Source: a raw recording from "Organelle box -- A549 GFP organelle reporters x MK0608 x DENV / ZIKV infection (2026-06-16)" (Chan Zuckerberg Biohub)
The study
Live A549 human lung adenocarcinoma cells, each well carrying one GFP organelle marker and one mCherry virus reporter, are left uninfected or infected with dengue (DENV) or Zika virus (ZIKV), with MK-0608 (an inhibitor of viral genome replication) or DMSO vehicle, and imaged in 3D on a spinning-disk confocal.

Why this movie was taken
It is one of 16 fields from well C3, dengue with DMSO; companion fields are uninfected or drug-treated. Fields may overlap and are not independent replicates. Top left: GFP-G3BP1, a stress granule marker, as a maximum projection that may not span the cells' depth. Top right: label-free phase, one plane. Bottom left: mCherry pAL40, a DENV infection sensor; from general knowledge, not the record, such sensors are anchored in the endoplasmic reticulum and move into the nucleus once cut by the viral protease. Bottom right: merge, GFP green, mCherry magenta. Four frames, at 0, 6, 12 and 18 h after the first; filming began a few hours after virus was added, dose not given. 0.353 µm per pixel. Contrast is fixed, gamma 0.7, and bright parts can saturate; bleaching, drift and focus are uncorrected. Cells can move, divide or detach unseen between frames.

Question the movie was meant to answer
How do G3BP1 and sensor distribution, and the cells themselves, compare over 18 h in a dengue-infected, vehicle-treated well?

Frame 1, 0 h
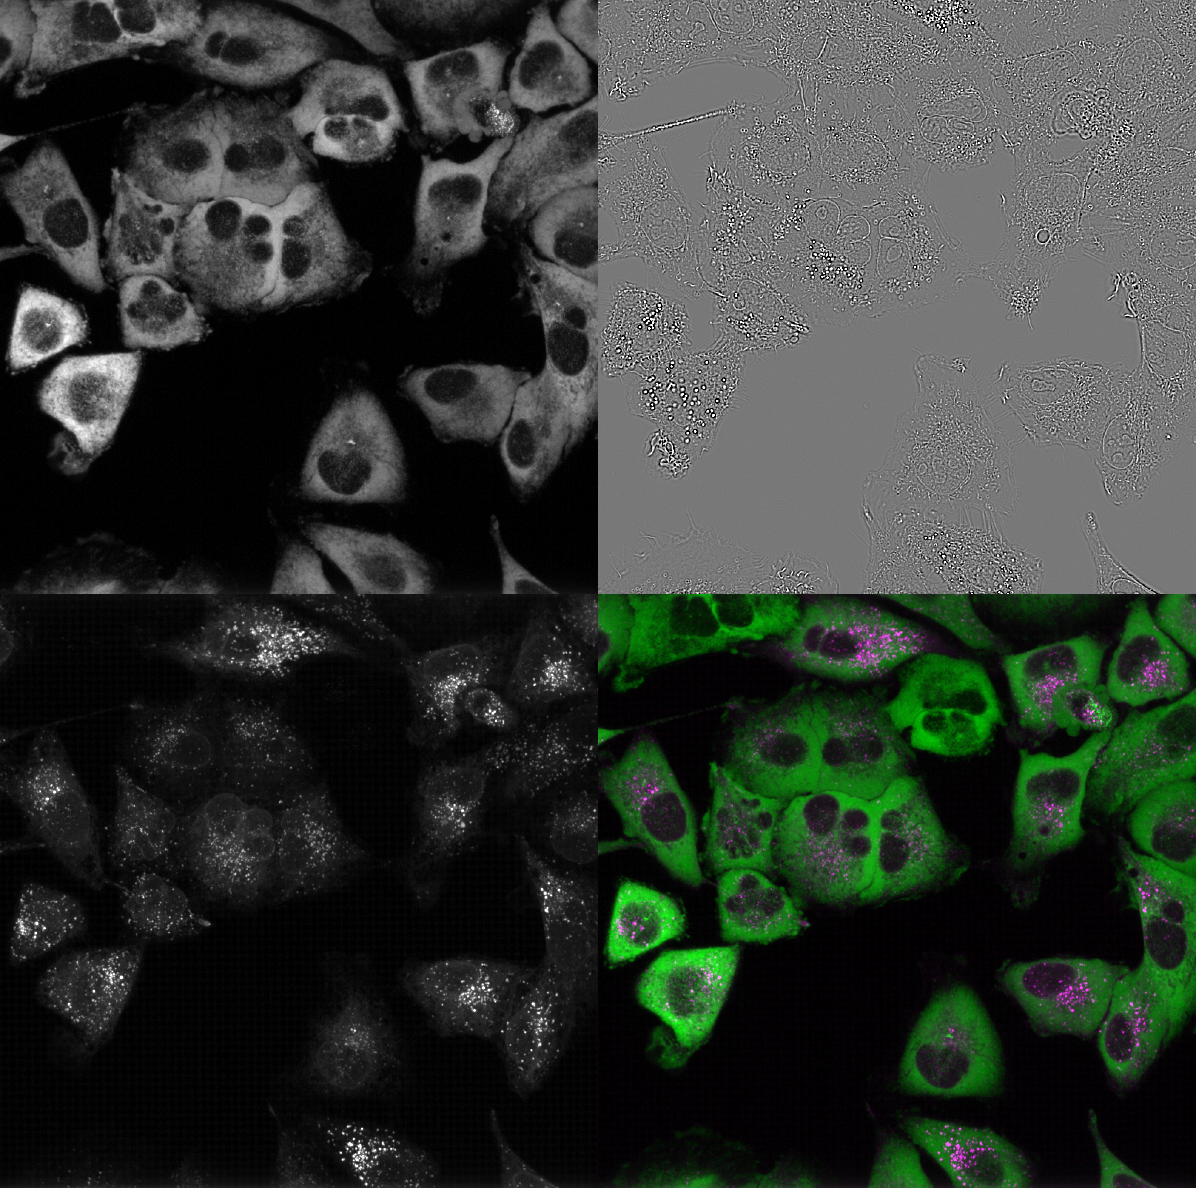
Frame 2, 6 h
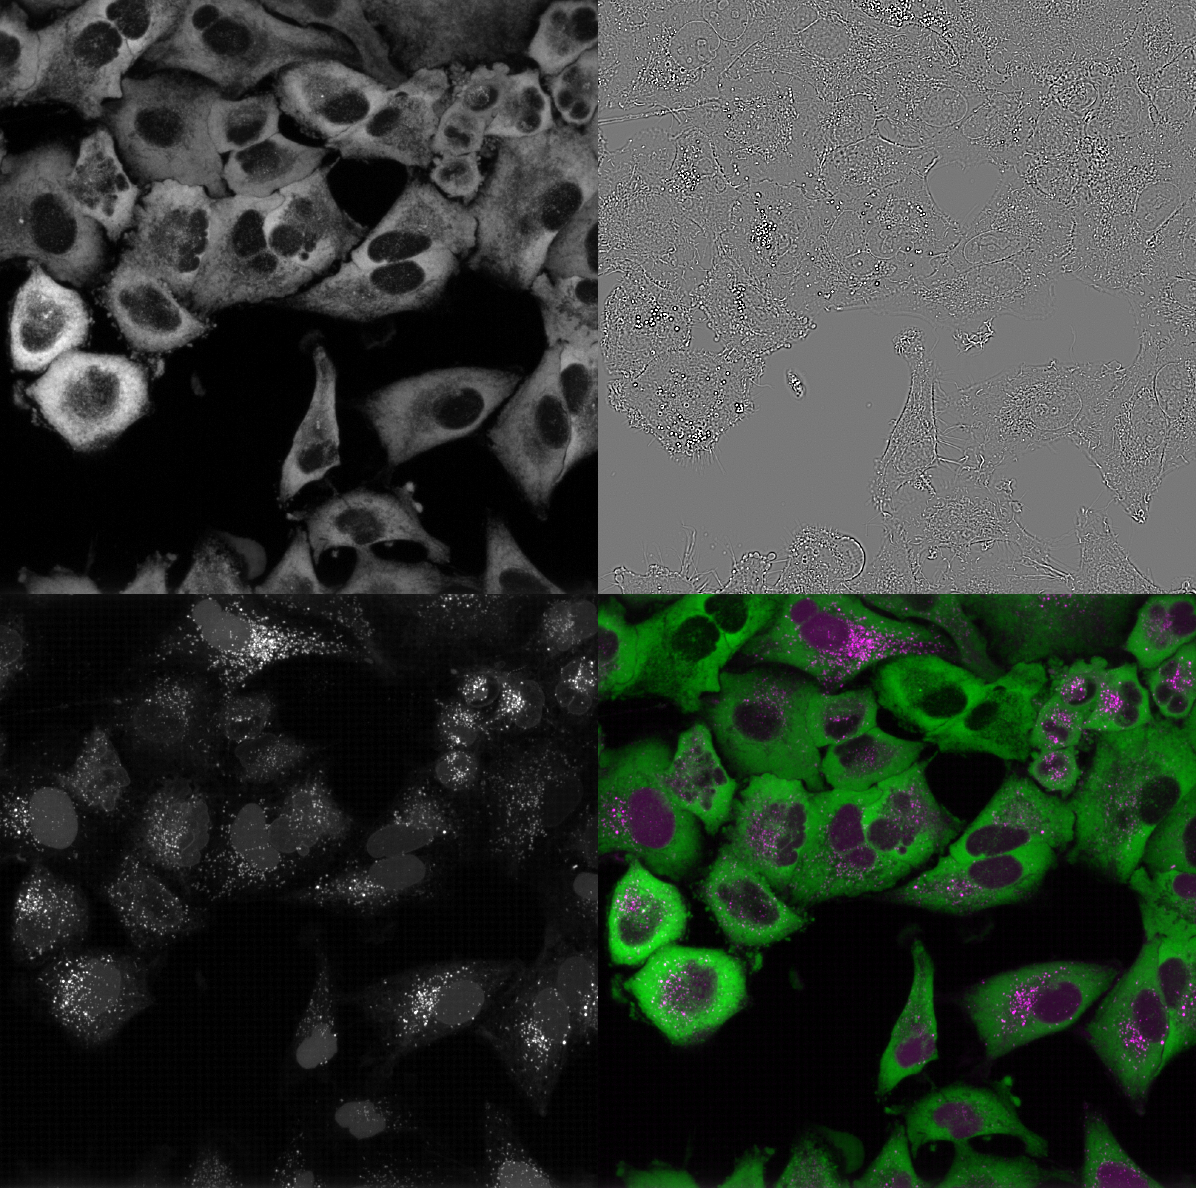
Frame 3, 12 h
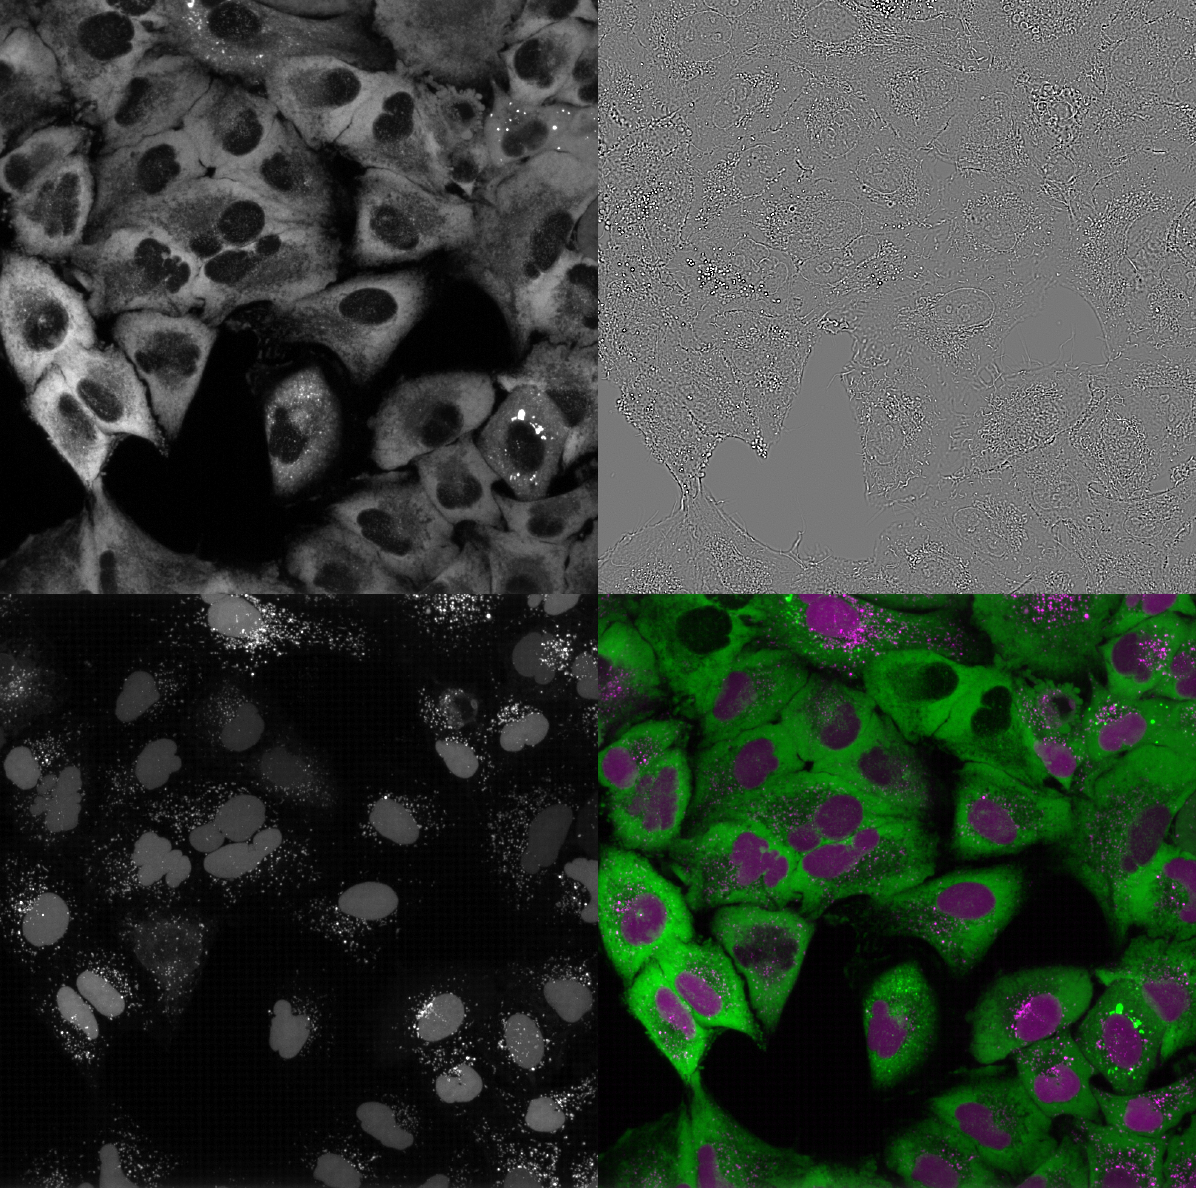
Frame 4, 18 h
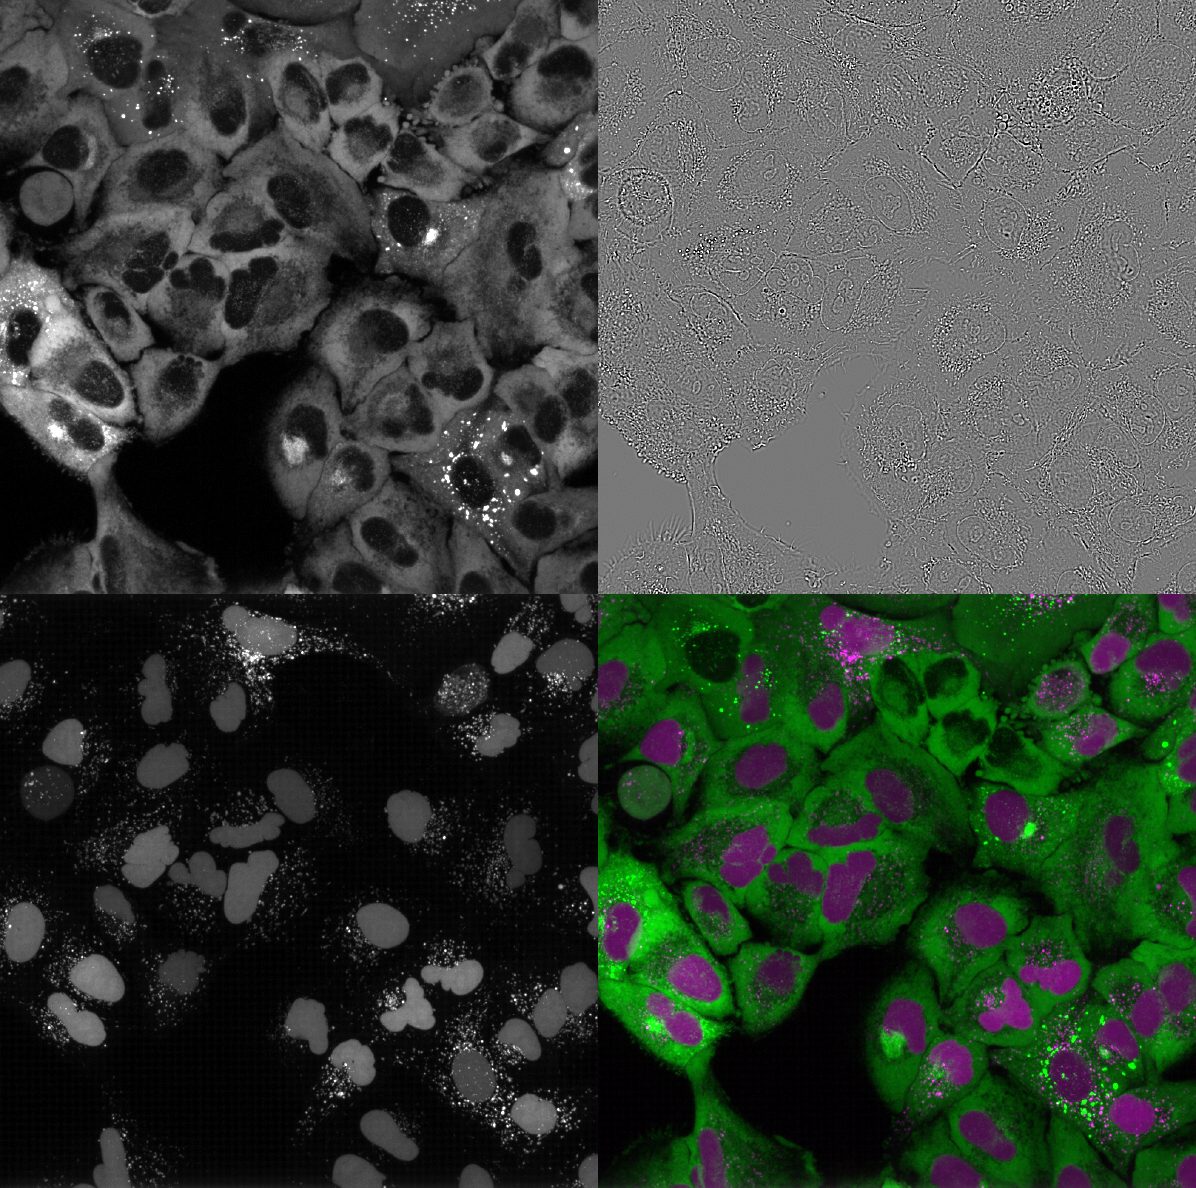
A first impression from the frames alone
G3BP1 gathers late into a fluffy patch against the nucleus. At 18 h several sensor-positive cells hold one irregular, soft-edged G3BP1 patch beside the nucleus or in its indentation, unlike the round scattered granules nearby. The position resembles the centrosome and ER-Golgi region, where flavivirus replication membranes and aggresomes can also collect. The patch may be G3BP1 recruited to viral RNA or membranes, or an aggresome of the GFP fusion. No patches of this size are visible at 0 or 6 h.

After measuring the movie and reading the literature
Stress-granule protein gathers beside nuclei in dengue-treated cells
By 18 hours, at least 15 cells across four fields of one dengue-infected well held a soft patch of the stress-granule protein G3BP1 against the nucleus, while one uninfected field and one drug-treated infected field showed no clear one; what the patch contains was not tested.

Tests missing first. Nothing in these movies marks viral RNA, replication membranes, translation factors or aggresomes, so the nature of the patch is untested. Specificity of the nuclear sensor was attempted and not shown: a fixed-threshold count did not separate wells and the per-nucleus measurement gave no output. There is one well per condition.

What is seen. By 18 h, five cells of this dengue field, and a sixth more weakly, carry one irregular GFP-G3BP1 patch against the nucleus or in its hollow. The patches measure 12-64 square micrometres and average 1.7-3.4 times the local cytoplasm; C and D are partly saturated. Every well has a much smaller juxtanuclear speck from the start.

In a shuffled set of 99 bright candidates from six movies I scored 16 patches: 15 of 42 candidates at 18 h in the four dengue-vehicle fields and one at 12 h. The uninfected field gave 0 of 11 and the dengue plus MK-0608 field 0 of 3, but at 18 h these controls supplied only 3 and 1 candidates, so the count alone does not prove a difference. I had seen the fields beforehand. A faint uninfected spot at 12 h and a granular cluster in a blebbing cell at 0 h were left undecided. Raw detector counts overlap between wells.

Interpretation. Bright expressers in the uninfected field lack patches, and five of six measured patch cells express near the field median, which weighs against simple overexpression aggregates. Pixel correlation with mCherry is near zero, against bleed-through, yet mean mCherry is 1.1-2.1 times higher inside all six patches, so extra thickness contributes or red puncta cluster there. The GFP image is a maximum projection that may not span the cell; stacking could exaggerate a patch, but is unlikely alone to give sharp, textured 2-3-fold contrast. The z-stack would settle it. Fourteen of 16 patch cells have clear nuclear mCherry and two do not. I favour gathering at the juxtanuclear replication region at about 50%; clustered stress granules (25%) and an aggresome (15%) remain open. In one cell, fine puncta at 12 h precede a patch at 18 h, with identity inferred across the gap.

Known work. The nearest paper opened shows G3BP1 on Zika dsRNA and in replication complexes in fixed Huh7 cells; G3BP1 also meets dengue RNA in puncta and gathers at arterivirus replication sites. What remains possibly new is the live timing in dengue and the coexistence of one patch with scattered granules. Decisive tests: dsRNA, NS3, eIF3, p62 and vimentin staining, cycloheximide, and expression-matched blind counts in independent wells.

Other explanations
1) Stress granules clustered at the centrosome, without viral membranes or RNA (about 25%). For: granules appear at the same times and in some of the same cells (C, D, E); puncta precede the patch in A; a juxtanuclear speck is present from the start. Against: soft, irregular shape up to 64 um2; A and F have few separate granules at 18 h. Needs eIF3/TIA1 staining and cycloheximide.
2) Aggresome of the GFP fusion, possibly infection-induced (about 15%). For: position. Against: bright expressers in the uninfected field show none. Expression-matched counts were not made. Needs p62, vimentin, gamma-tubulin.
3) Thick cytoplasm or layers stacked by the maximum projection (about 5%). For: mean mCherry is also raised 1.1-2.1x in all six patches, and thick zones confused the detector. Against: G3BP1 rises 1.7-3.4x with sharp texture. Needs the z-stack.
4) Well, density or focus effect rather than infection (about 4%). Against: control fields also become dense by 18 h. Cannot be excluded with one well each.
5) Red bleed-through or autofluorescence (about 1%). Against: near-zero pixel correlation; red puncta elsewhere are not green. The raised mean mCherry is a point for it.

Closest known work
Nearest: PMC6613768 (opened): Zika in fixed Huh7 cells; G3BP1 is diffuse in mock cells but strongly colocalizes with dsRNA, is present in isolated replication complexes and colocalizes with envelope protein. Same: flavivirus, G3BP1 redistribution. Differs: Zika, Huh7, fixed, no time course. Its Fig. 5A caption suggests the nearest image.
PMC4081823 (passages): dengue-2 in HuH-7; G3BP1 colocalizes with viral RNA at 24 h in cytoplasmic puncta (Fig. S6 caption) and dengue induces few TIAR granules. Differs: puncta, not one juxtanuclear patch; fixed.
PMC12282152 (passages): an arterivirus redistributes G3BP1 to the dsRNA region, later asymmetrically, without eIF3A/eIF4G. Similar event, unrelated virus.
PMC10830107 (passages): A549; G3BP1-dependent condensation of West Nile and Zika RNA correlates with disrupted replication organelles. This patch is not described in the passages read.
PMC5225315 (passages): dengue and Zika suppress stress granules; differs from the late granules here.
Not opened, seen only as citations: Emara & Brinton 2007, Hou 2017.
Left as possibly new: live timing in dengue, one large patch, and patch and scattered granules in the same cell.

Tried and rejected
Four detector versions were dropped: cell corners, thick cytoplasm and bright neighbours dominated. The fifth is also unspecific, and its raw counts do not separate uninfected from infected fields except weakly at 18 h; it was used only to supply shuffled candidates, and at ratio 1.9 it misses F. A count of nuclear mCherry objects at a fixed threshold failed to separate wells (frames 1-4: uninfected 22,31,35,38; MK 26,28,27,41; C3_9 17,21,30,36), so nuclear mCherry is not shown here to be specific to infection. A per-nucleus mCherry measurement and control images gave no output, and no call remained to repeat it. Fields A3_0, B3_4, B3_8 and D3_15 were not opened (five-movie limit), so uninfected + MK-0608 was not examined.

